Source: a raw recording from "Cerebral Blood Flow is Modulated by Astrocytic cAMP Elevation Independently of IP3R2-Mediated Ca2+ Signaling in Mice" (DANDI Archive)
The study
The authors express bPAC, a bacterial adenylyl cyclase that makes cAMP under blue light, in mouse cortical astrocytes by AAV. They ask whether raising astrocyte cAMP changes vessel diameter, and whether that needs calcium release through IP3R2.

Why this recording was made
It is one of many, not chosen for what it shows; the collection compares bPAC with control mice and 3 s with 200 ms pulses. A male C57BL/6J bPAC mouse, 11 weeks, under ketamine-xylazine, is filmed from above over somatosensory cortex with a one-photon macroscope. Pink Flamindo in astrocytes brightens as cAMP rises; vessels are dark and single cells are not resolved. Left: fluorescence, fixed contrast, gamma 0.7. Right: smoothed brightness change from the first 18 s (mid-grey none, white brighter, black dimmer; black to white is -12.6% to +12.6%). Blue light is on from 18.9 to 21.9 s; the even flash then is light leaking into the camera. The clip is an excerpt, 0 to 119.2 s, 150 frames about 0.8 s apart, each averaging four raw frames. Scale not recorded. Motion and bleaching are uncorrected; blood volume, movement and bleaching also change brightness. The view may be rotated or mirrored.

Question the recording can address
Does brightness over the cortex and its vessels change after the blue-light pulse, and if so in which direction, when and where?

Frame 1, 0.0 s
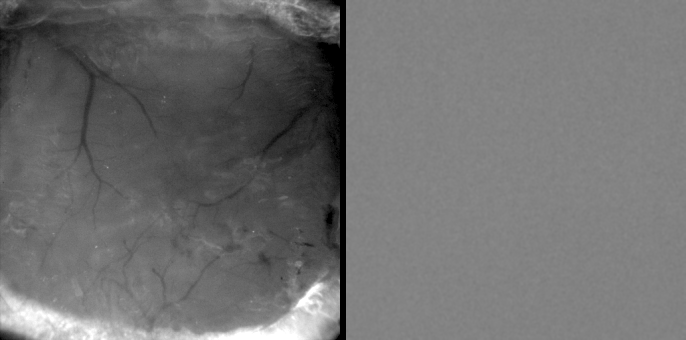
Astrocytes in the somatosensory cortex tile the tissue and wrap its blood vessels with endfeet, so they can sense nearby neural activity and influence vessel tone. Here they carry two proteins: bPAC, which turns ATP into cAMP under blue light, and Pink Flamindo, which brightens as cAMP rises. In astrocytes, cAMP is normally set by Gs- and Gi-coupled receptors, adenylyl cyclases and phosphodiesterases; bPAC bypasses the receptors. Its cAMP could act through PKA or Epac, perhaps engaging IP3R2 calcium release, and change the signals that reach vascular smooth muscle and pericytes. The experiment asks whether vessels then widen or narrow.

At this moment the cortex is unstimulated, under ketamine-xylazine, with blue light still about 19 s away. Branching surface vessels stand out dark against diffuse astrocyte fluorescence, probably because haemoglobin absorbs light and blood carries no sensor. The brightness-change map is nearly uniform and close to mid-grey, with no patch or vessel outline, so neither cAMP nor blood volume shows a local departure from its early average. That map is referenced to these same first 18 s, so it gives no absolute cAMP level, and the glow blends many cells with tissue background.

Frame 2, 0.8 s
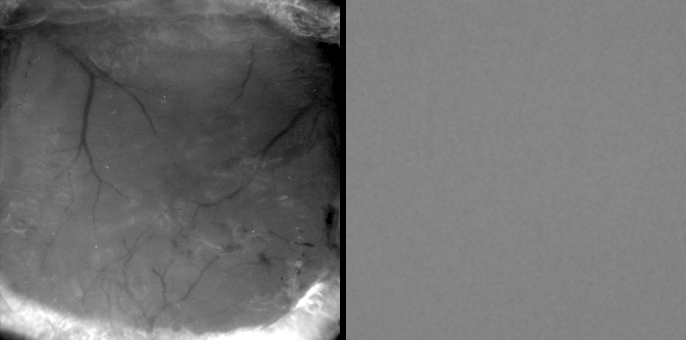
The astrocytes and vessels did not visibly change over this 0.8 s. The brightness-change map stays close to mid-grey, with only fine grain that differs from one frame to the next, and the surface vessels keep the same course and apparent width. That is what an unstimulated network should look like if cAMP synthesis and phosphodiesterase breakdown are roughly in balance, and it suggests that any dark activity of bPAC, which would make some cAMP without blue light, is at least not climbing quickly. Two frames this close together cannot test slower processes: vasomotion in arterioles typically cycles over about ten seconds, and bleaching would build up more gradually still. A steady map also does not prove that cAMP is low, only that Pink Flamindo brightness is holding near its early average.

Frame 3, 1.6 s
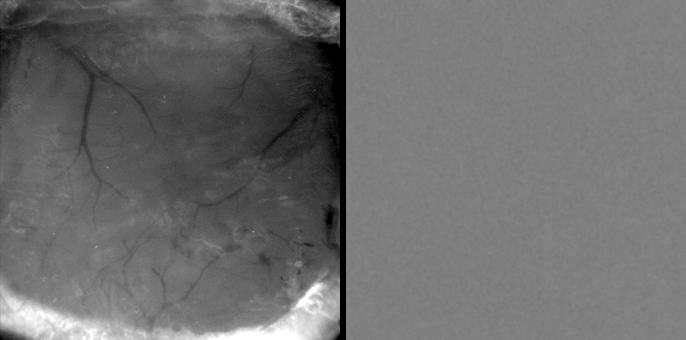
The astrocyte network and its vessels remain at rest, with no event I would attribute to cAMP. The brightness-change map is a shade darker than at 0.8 s, by well under 1%, and the shift is even across the field, with no vessel outline or local patch. A cAMP fall in astrocytes should follow where Pink Flamindo is expressed, and a rise in blood volume should be strongest along vessels and their territories. This dimming appears to extend equally over the bright margins around the cortex, so a small change in excitation light or early bleaching is more likely than signalling, though one step cannot separate a drift from flicker. The surface vessels keep their course and apparent width, giving no sign of a change in tone. Any response after the blue light will need to exceed such field-wide shifts, or show a spatial pattern they lack.

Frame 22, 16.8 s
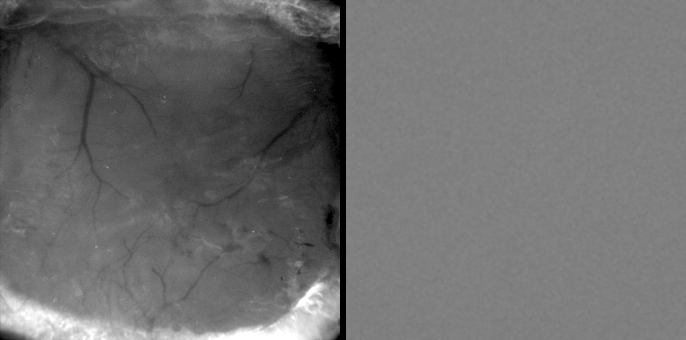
The astrocytes hold a steady baseline for another 15 s, up to about 2 s before the blue light. The brightness-change map stays near mid-grey, so cAMP production and breakdown probably remain balanced at the scale this tissue-wide signal can detect. Xylazine may help: as an α2 agonist it quiets noradrenaline release, which in awake mice is a major drive to astrocyte β-receptors and thus to cAMP.

The stretch is now long enough for a roughly ten-second vasomotion cycle, yet no vessel outline appears in the map and the surface vessels keep their apparent width. Any oscillation in tone is therefore too small to see here. The dimming at 1.6 s did not build up: the first two frames sit about 0.4% above the rest, and the later ones wander within about 0.2%. A brief settling of the light source or flicker fits this better than rapid bleaching. A drift of only a percent or two over minutes would change this short stretch by a few tenths of a percent at most, so it is not excluded.

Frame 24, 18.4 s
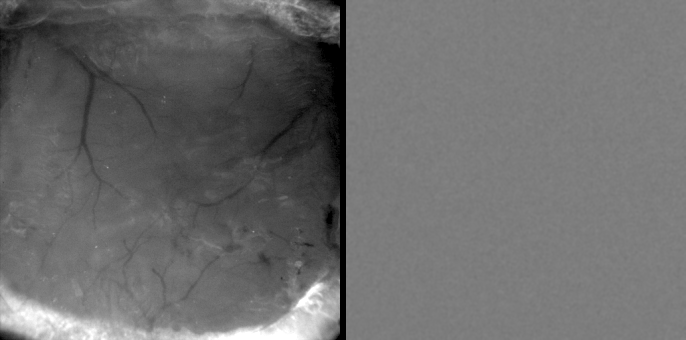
The astrocytes and vessels reach the end of the baseline without a visible change, about half a second before the blue light. The brightness-change map dips by a fraction of a percent from 16.8 s, but evenly and without a vessel outline or patch, so this is the same field-wide flicker seen at 1.6 s rather than a fall in cAMP. The surface vessels keep their apparent width.

No flash is present yet, so bPAC has presumably not been driven beyond its dark activity. Once lit, bPAC should begin making cAMP within the pulse, while in other preparations its activity decays over some seconds to tens of seconds after the light ends. A Pink Flamindo rise would therefore be expected to outlast the flash and follow the expressing tissue. A vascular response would need further steps from astrocyte to vessel wall, and more blood would darken the signal, opposing any sensor brightening.

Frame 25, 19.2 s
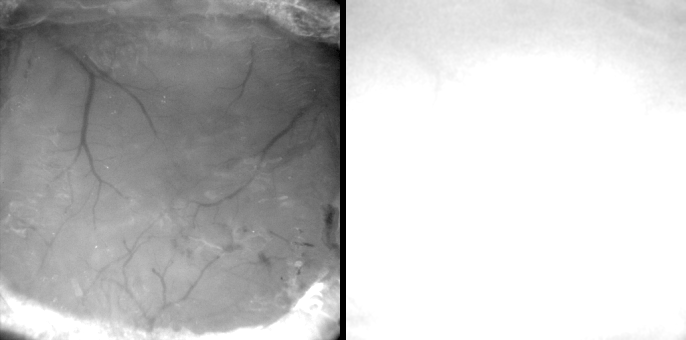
Blue light is now reaching the astrocytes, so bPAC's flavin-binding BLUF domain should be absorbing it and switching on the attached cyclase, which starts converting ATP to cAMP. The frames cannot show that step yet. The whole field brightens at once, beyond the map's +12.6% limit over most of the cortex, only about 0.3 s after light onset. Light leaking into the camera explains this better than Pink Flamindo, because cAMP must first accumulate and bind the sensor, and the non-neural margins brighten too.

The brightening is weaker toward one edge of the cortex, and a large vessel there is faintly less bright than its surroundings. This probably reflects uneven blue illumination and absorption by haemoglobin, rather than local differences in cAMP. The surface vessels keep their apparent width, so no change in tone has begun that can be seen here. Any sensor response must be read after 21.9 s.

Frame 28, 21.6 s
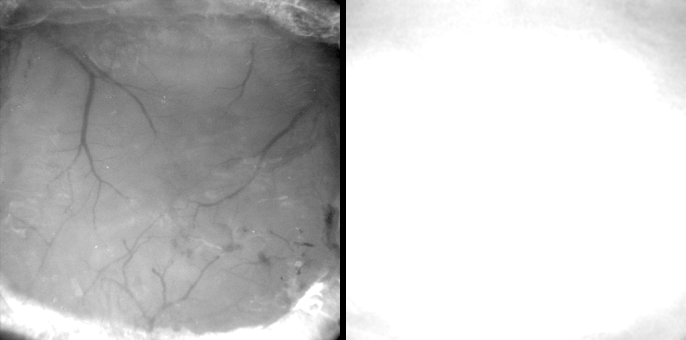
The astrocytes have now been lit for nearly the whole 3 s pulse, so bPAC is probably making cAMP faster than phosphodiesterases break it down. Light leaking into the camera still dominates and holds most of the map beyond its upper limit, but the fluorescence view is not saturated. There the cortex brightens by roughly another two percent of baseline between 20.0 and 20.8 s, two frames taken with the light on throughout. A constant leak would not climb, so this probably includes the first Pink Flamindo response, although lamp warm-up or photoactivation of the sensor could add to it. In the same mouse, a 200 ms pulse already left the cortex several percent brighter about a second later, so a response this early is plausible.

Brightness then eases by 21.6 s over the whole field, margins included. This most likely means that part of that averaged frame fell after the light ended, not that cAMP reversed.

The surface vessels keep their course and apparent width, so any signal from astrocytes to smooth muscle has not visibly altered tone within about 3 s.

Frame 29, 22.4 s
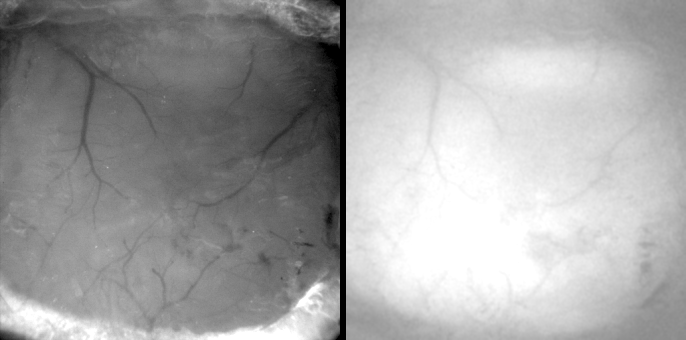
The astrocytes now probably hold raised cAMP. The blue light ended about half a second ago, yet Pink Flamindo brightness stays well above baseline across the cortex. It is strongest, beyond the map's upper limit, in one broad patch, with a second, weaker bright zone on the opposite side of the cortex. A light leak should have ended with the pulse, whereas cAMP persists until phosphodiesterases clear it. The patches may mark denser bPAC or sensor expression, or stronger illumination.

The rise is not proven to be cAMP alone. Pink Flamindo derives from mApple, and in other mApple-based sensors blue light itself causes transient brightening, so control mice and the decay time matter. The non-neural margins are also modestly raised, which suggests scattered glow or some leftover light.

Vessels stand out as less bright lines, as expected where sensor-free blood masks the tissue. Their apparent width is unchanged, so this does not indicate dilation.

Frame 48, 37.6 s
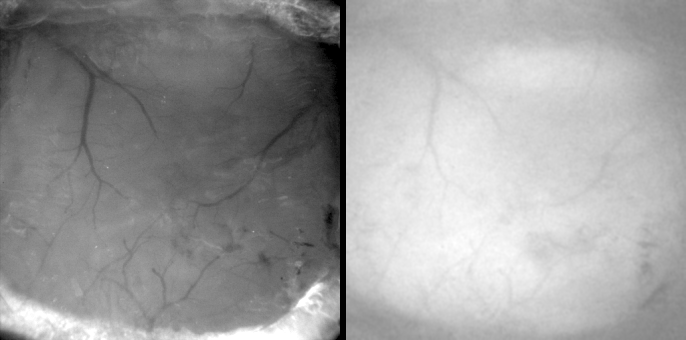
The astrocytes keep a raised signal about 16 s after the light ended, probably because cAMP stays high while bPAC activity fades over seconds to tens of seconds; in neurons the cAMP-gated current after a brief bPAC pulse halves in about 10 s (PMC8522238). Pink Flamindo brightness over the cortex slips from about 9.8% above baseline at 22.4 s to 9.0% by 24.8 s, with the largest early loss in the brightest patch, then only to about 8.5% by 37.6 s, keeping the same two bright zones.

The small early loss may include blue-light photoactivation relaxing: another mApple-based sensor does this with a time constant near half a second (PMC11095934). That is far too brief for the plateau, and a control mouse given a 200 ms pulse was back at baseline in the next frame, so the plateau better fits cAMP.

No second rise follows the light here, although after a 200 ms pulse in this same mouse the signal went on climbing for several seconds. After 3 s of light, cAMP may already have plateaued or the sensor may be near saturation. Surface vessels show no clear change in width, so a vascular response is not established.

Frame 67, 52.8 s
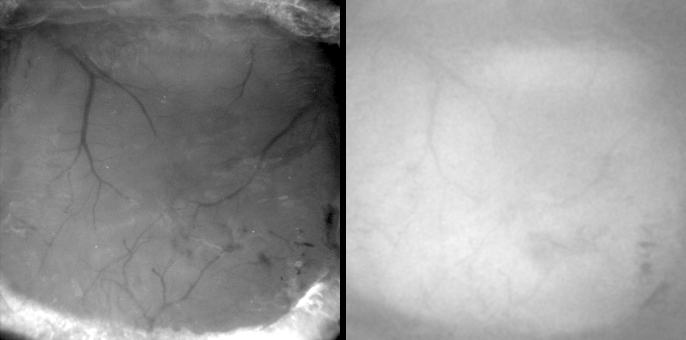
The astrocytes still hold a raised signal about 31 s after the light ended, and it is declining slowly, as expected if phosphodiesterases now slightly outpace the cAMP still being made by decaying bPAC. Pink Flamindo brightness over the cortex drifts down from about 8.5% to 7.6% above baseline with no abrupt step, and keeps the same two bright zones. That persistence fits lingering cAMP better than an optical after-effect of the flash. A control mouse given a 200 ms pulse showed no lasting rise, though only a control given 3 s of light would be a matched test.

Vessel outlines in the map vary between frames no more than they did at baseline, and are fainter overall than at 37.6 s. They fade in proportion to the surrounding tissue, as sensor-free vessels should. Growing blood volume in the surface vessels should have darkened them further, so their dilation is an unlikely main cause of the fade; capillary changes remain possible. The nearly flat baseline also argues against steady bleaching as the main cause. Vessel widths show no clear change.

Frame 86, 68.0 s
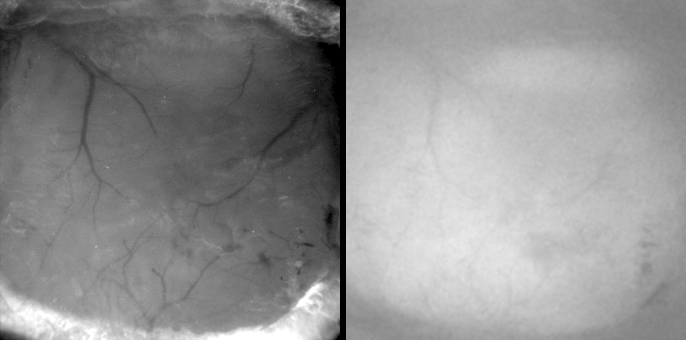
The astrocytes are still slowly losing Pink Flamindo signal about 46 s after the light ended, probably because phosphodiesterases are clearing cAMP faster than it is now made. Given the decay times known for bPAC, little of it should remain active, so such a long tail suggests slow breakdown or a sensor still close to saturation, which would hide part of the cAMP fall. The cortex drops from about 7.6% to 6.5% above baseline over these 15 s, smoothly and without a step, somewhat faster than in the previous 15 s.

The fade is uneven. The weaker bright zone loses about 1.7% of baseline while the brightest patch on the opposite side loses about 1%. Less bPAC, less blue light or more phosphodiesterase activity there could each bring cAMP down sooner. Both zones fade in place, with no front spreading between them, so nothing suggests cAMP signalling travelling from one region to another. The margin beside the weaker zone dims with it, as scattered glow would, while the far margins lose only a few tenths of a percent. Surface vessels keep their apparent width and do not darken in the map, so a change in tone is still not evident.

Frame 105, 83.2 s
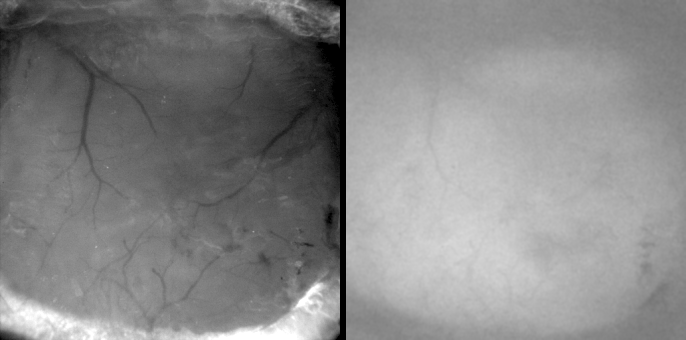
The astrocytes keep losing Pink Flamindo signal, probably because phosphodiesterases are still clearing cAMP about 61 s after the light ended. The cortex falls from about 6.5% to 4.8% above baseline, smoothly and slightly faster than before. A fall that steepens rather than flattens is what a sensor leaving near-saturation would show, because the first part of the cAMP decline then costs little brightness.

The regions continue to separate: the weaker bright zone loses about 2% of baseline and the brightest patch about 1.3%. The margin beside the weaker zone loses nearly as much as the cortex, but margins farther away lose only about half a percent. Glow from the fading zone can account for much of that unequal margin loss, and the far margins leave room for only a smaller field-wide drift.

Vessel outlines in the map fade steadily, keeping about the same proportion to the surrounding tissue signal, as sensor-free vessels should. The surface vessels keep their apparent width. No sustained dilation or constriction is evident, though changes of a few percent would be missed here.

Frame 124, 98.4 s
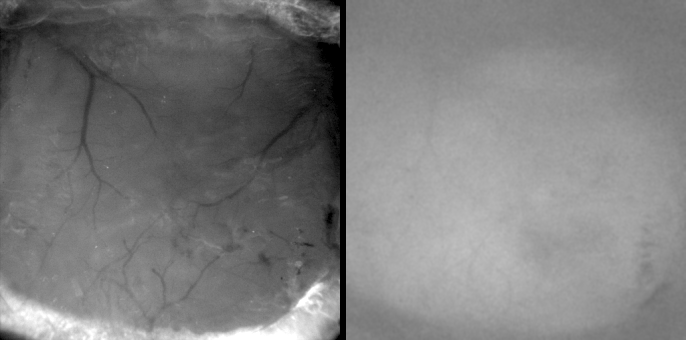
The astrocytes keep losing Pink Flamindo signal, probably because phosphodiesterases are still bringing cAMP back toward its resting level about 76 s after the light ended. The cortex falls from about 4.8% to 3.0% above baseline, the steepest stretch so far at roughly 0.13% of baseline per second. Simple first-order clearance read by an unsaturated sensor should slow as it nears baseline. The acceleration therefore fits a sensor leaving near-saturation. Drift alone is too weak an explanation: a control mouse drifted by only one to two percent over two minutes.

The tissue around the fine branching vessels now falls behind its surroundings and begins to show a rounded outline. Averaged over the area, it was nearly as bright as the adjacent ring soon after the light, and its deficit has grown gradually to about 0.6% of baseline. Weaker sensor expression alone would not turn an equal signal into a growing deficit, so this tissue is losing its signal sooner, probably because less cAMP was made there or it is cleared faster. Local blood or focus could add to the fine dark structure seen inside it from the start. The main surface vessel's outline fades with the tissue and its width looks unchanged, so dilation is still not evident.

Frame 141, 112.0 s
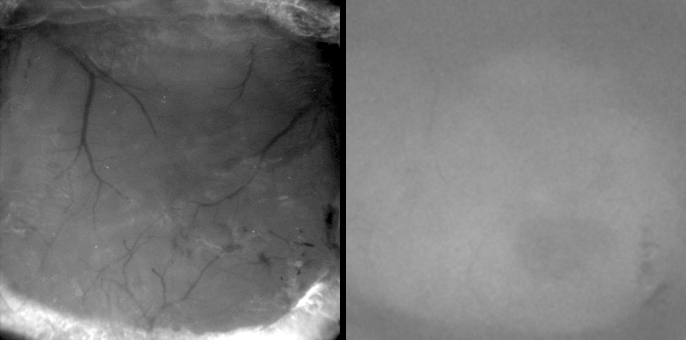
The astrocytes keep losing Pink Flamindo signal, as expected if phosphodiesterases are still lowering cAMP about 90 s after the light. The cortex falls by roughly another 1.5% of baseline but stays above it. The margins reach or dip just below baseline, as some field-wide drift would produce.

The tissue around the fine branching vessels completes a change already under way: its outline, emerging by about 98 to 104 s, is now a clear rounded edge. It lies about 0.8% of baseline below the ring around it, and up to 2% below the brightest patch on one side, while still above its own early average. Its edge creeps outward only slightly. The same rounded area appeared in the same place in this mouse after a 200 ms pulse, at about 40 to 55 s, when the signal there had decayed to a similar level. That ties it to the stage of decay rather than to a chance event, and makes a spreading depolarization unlikely. This tissue probably made less cAMP or clears it faster; a repeatable local change in capillary blood or pH is harder to exclude. Nearby vessels show no obvious width change.

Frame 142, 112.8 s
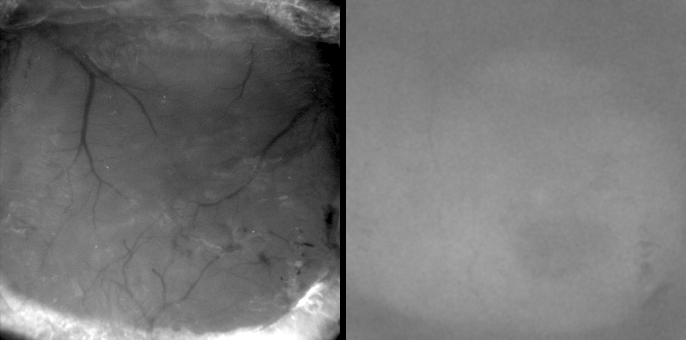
The astrocytes and vessels show no new event over this 0.8 s. The cortex and its margins dim together by about half a percent, which resembles the frame-to-frame flicker of the baseline more than a sudden loss of cAMP. Phosphodiesterases are probably still lowering cAMP, but one step this short cannot show it.

The dimmer tissue around the fine branching vessels keeps its place, size and depth, about 0.8% of baseline below its surroundings. The common dimming therefore leaves the local difference untouched, as expected if the area marks tissue further along in losing its signal rather than a process advancing now. The main surface vessel's faint outline in the map and its width are unchanged within the noise, so nothing indicates altered tone.

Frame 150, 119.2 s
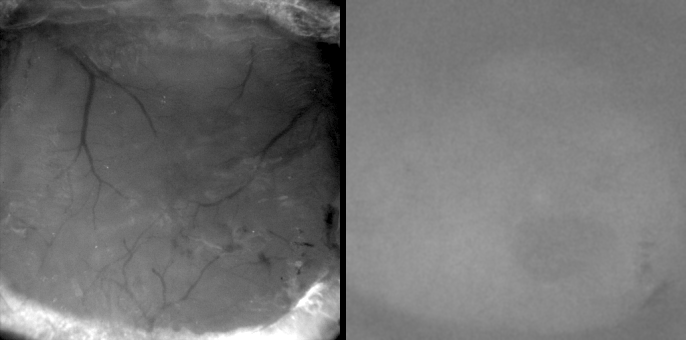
The astrocytes have lost most of the light-evoked Pink Flamindo rise about 97 s after the pulse, probably because phosphodiesterases have lowered cAMP. Most of the cortex now sits about 1% above its early average, and the brightest patch about 2%, with roughly half a percent lost over these 6 s. The outer margins lie about 0.5 to 1.5% below baseline. Recordings of a control mouse and of this mouse after a 200 ms pulse also ended about 2 to 2.5% low, so slow drift or bleaching probably hides part of the remaining rise, and cAMP may not be fully back to rest.

The dimmer tissue around the fine branching vessels persists, still about 0.8% below the ring around it, and its edge has moved outward only slightly since 112.0 s. A similar rounded area formed in this mouse after the shorter pulse and later faded as the surrounding signal also ran out, so it probably marks tissue that loses its cAMP signal sooner than its neighbours. Local blood or pH changes are not measured here.

The surface vessels keep their apparent width to within a few percent, so a broad, lasting brightness rise is shown here, but no vascular response.

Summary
Cortical astrocytes wrap vessels with endfeet. In these astrocytes bPAC makes cAMP under blue light, phosphodiesterases break it down, and Pink Flamindo brightens as it rises.

From 0 to 18.4 s the tissue held a nearly flat baseline. During the 18.9–21.9 s pulse, leaked light dominated, although brightness climbed by about 2% between two fully lit frames, probably including the first sensor response. At 22.4 s, after the light ended, the cortex averaged about 10% above baseline, brightest in one broad patch (about 13%) and weaker in a second zone. It then held a slowly sagging plateau (8.5% at 37.6 s, 6.5% at 68.0 s) before falling faster: 4.8% at 83.2 s, 3.0% at 98.4 s and about 1% at 119.2 s, when the brightest patch was still near 2%. The second zone faded sooner than the brightest patch. This course probably reflects cAMP clearance. Slow drift also contributes, since margins end about 0.5 to 1.5% below baseline.

Tissue near fine branching vessels lost its signal sooner than its surroundings, from about 60 s, and stood out as a rounded, dimmer area by about 100 s. Surface vessels showed no clear width change.

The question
Largely answered for brightness. It rises across the cortex: the 18.4 s frame is flat, while 22.4 and 37.6 s are well raised, unevenly, and the rise decays over about 97 s. Its exact onset is masked by the flash. A control mouse given 200 ms of light returned to baseline in the next frame, whereas this same mouse given 200 ms rose to about 7% over several seconds and returned to baseline by about 60 s. The persistence therefore fits bPAC-made cAMP better than sensor photoactivation, which in another mApple sensor lasts about a second (PMC11095934). A control given 3 s of light was not compared.

Vessels brighten less than tissue (37.6 s), as sensor-free blood would, and their outlines fade in proportion to it (83.2 s). That is not evidence of dilation or constriction. Measured widths show no consistent change, but changes of a few percent would be missed, and capillaries are not resolved. IP3R2 is not tested.

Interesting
1. The rounded dimmer area was nearly as bright as its surroundings just after the light, then fell behind gradually, reaching a deficit of about 0.8% by 110 s. It appeared in the same place in this mouse after a 200 ms pulse, at about 40 to 55 s, when the signal was similarly decayed. That makes it repeatable and tied to the decay (fairly certain), and a spreading depolarization unlikely. Less bPAC or light, or faster phosphodiesterase clearance, is likeliest (moderate confidence); local blood or pH is possible. Histology of bPAC and haemoglobin imaging would test it.

2. The fall accelerates until about 98 s instead of slowing as first-order clearance would. In this mouse, 15 times more light gave only about 1.4 times the peak but a much longer response. A sensor near saturation explains both (moderate confidence); limits on bPAC are possible. Graded pulses, phosphodiesterase inhibition and a control given 3 s of light would separate them.

3. Vessels look more distinct while the tissue is bright (37.6 s), then return toward their 18.4 s contrast. Brighter surrounding tissue is likeliest; small-vessel dilation is possible (low confidence). A plasma dye with two-photon diameter measurements would tell.

